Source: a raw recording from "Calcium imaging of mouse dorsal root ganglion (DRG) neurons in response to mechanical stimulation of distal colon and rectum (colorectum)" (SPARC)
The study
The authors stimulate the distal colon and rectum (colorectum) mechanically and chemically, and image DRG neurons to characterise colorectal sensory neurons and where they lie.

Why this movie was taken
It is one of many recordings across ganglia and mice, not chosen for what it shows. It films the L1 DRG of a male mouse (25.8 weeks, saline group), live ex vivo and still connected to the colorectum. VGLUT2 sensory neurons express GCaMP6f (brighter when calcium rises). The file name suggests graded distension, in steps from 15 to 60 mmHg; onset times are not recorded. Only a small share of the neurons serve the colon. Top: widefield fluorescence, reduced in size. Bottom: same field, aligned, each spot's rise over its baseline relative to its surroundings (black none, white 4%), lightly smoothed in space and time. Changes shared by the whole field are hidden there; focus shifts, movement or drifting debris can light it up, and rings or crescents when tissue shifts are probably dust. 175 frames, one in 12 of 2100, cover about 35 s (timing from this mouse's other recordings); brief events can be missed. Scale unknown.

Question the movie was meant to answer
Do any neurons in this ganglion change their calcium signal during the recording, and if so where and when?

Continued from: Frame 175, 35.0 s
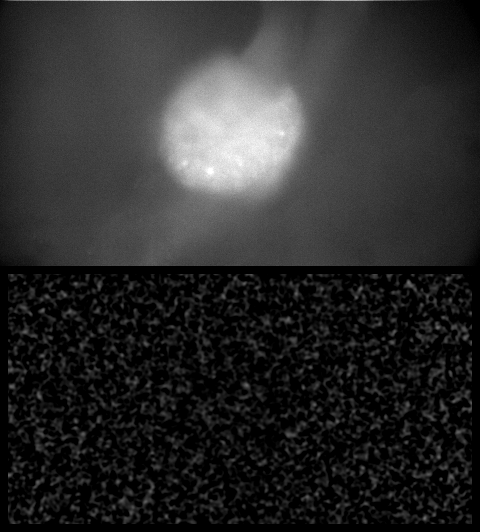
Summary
Sensory neurons in the L1 DRG carry signals from the periphery to the spinal cord. In other work, stretching the colon opens mechanically gated channels in their endings; spikes then reach the soma, where calcium enters and brightens GCaMP6f. Here the ganglion and its nerves shift in four episodes, from about 4.5, 10.9, 17.4 and 24.0 s, each lasting close to 5 s. They match the published sequence of 15, 30, 45 and 60 mmHg in 5-second steps (PMC6513768), and another distension recording of this ganglion shows the same pattern while two flow recordings do not, so they probably mark the pressure steps. No neuron responded detectably to the first two. A deep neuron toward the paired bundles probably raised its calcium by half to three-quarters of a percent from about 17.5 to 22.9 s, stayed silent through most of the fourth step, and rose again from about 29 s, peaking near 31.2 s and still raised at the end. A second neuron, just inward of the brightest marginal soma, rose from about 26.3 s, peaked at a little over 1% near 30.8 s and stayed above baseline to the end. Such long signals suit repeated spiking. The bright marginal somata showed no comparable rise.

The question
Yes, probably: two interior neurons changed their calcium, one at about 26.3–35.0 s, the other at about 17.5–22.9 and 29–35 s. The best evidence is comparison at matched tissue positions. The deep neuron is brighter in the third displaced period than in the fourth. The other neuron brightens while the tissue is still, and stands well above its level in the earlier released periods. Arcs that are probably dust instead switch on and off with the displacement. Both rises are small, below the 3% within 200 ms used to detect responses in related work (PMC6513768), and neither soma is distinct in single fluorescence images. Weak, deep or brief responses could be missed. Neither cell can be called colorectal: the pressure is inferred from tissue movement, one fell silent during the strongest step, and both stayed active after the last release.

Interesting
1. The same two places brighten in other recordings of this ganglion, at other times: the cell near the brightest soma at about 6–8.5 s during flow along the gut lining, and the deep cell at about 5–13 s in another distension recording, during the first probable step instead of the third. They may fire irregularly or spontaneously. Confidence is moderate that they are cells, low on the cause. Full-rate traces over repeated timed stimuli, with and without conduction block in the peripheral nerve, would test this.

2. The ganglion's movement may serve as a stimulus clock for recordings without onset times. The regions dim unequally and abruptly and recover on release, which bleaching would not do and a lamp change alone does not fit. Confidence is fairly high for the timing and moderate for the pressures. A simultaneous pressure record would settle it.

3. The first shift recovers only slightly, whereas the later ones mostly spring back, and another distension recording begins with the same large shift. The first filling may take up slack in the gut and nerves, which would also change how strongly later steps stretch the endings. Confidence is low. Measuring gut diameter and nerve displacement against pressure would test it.

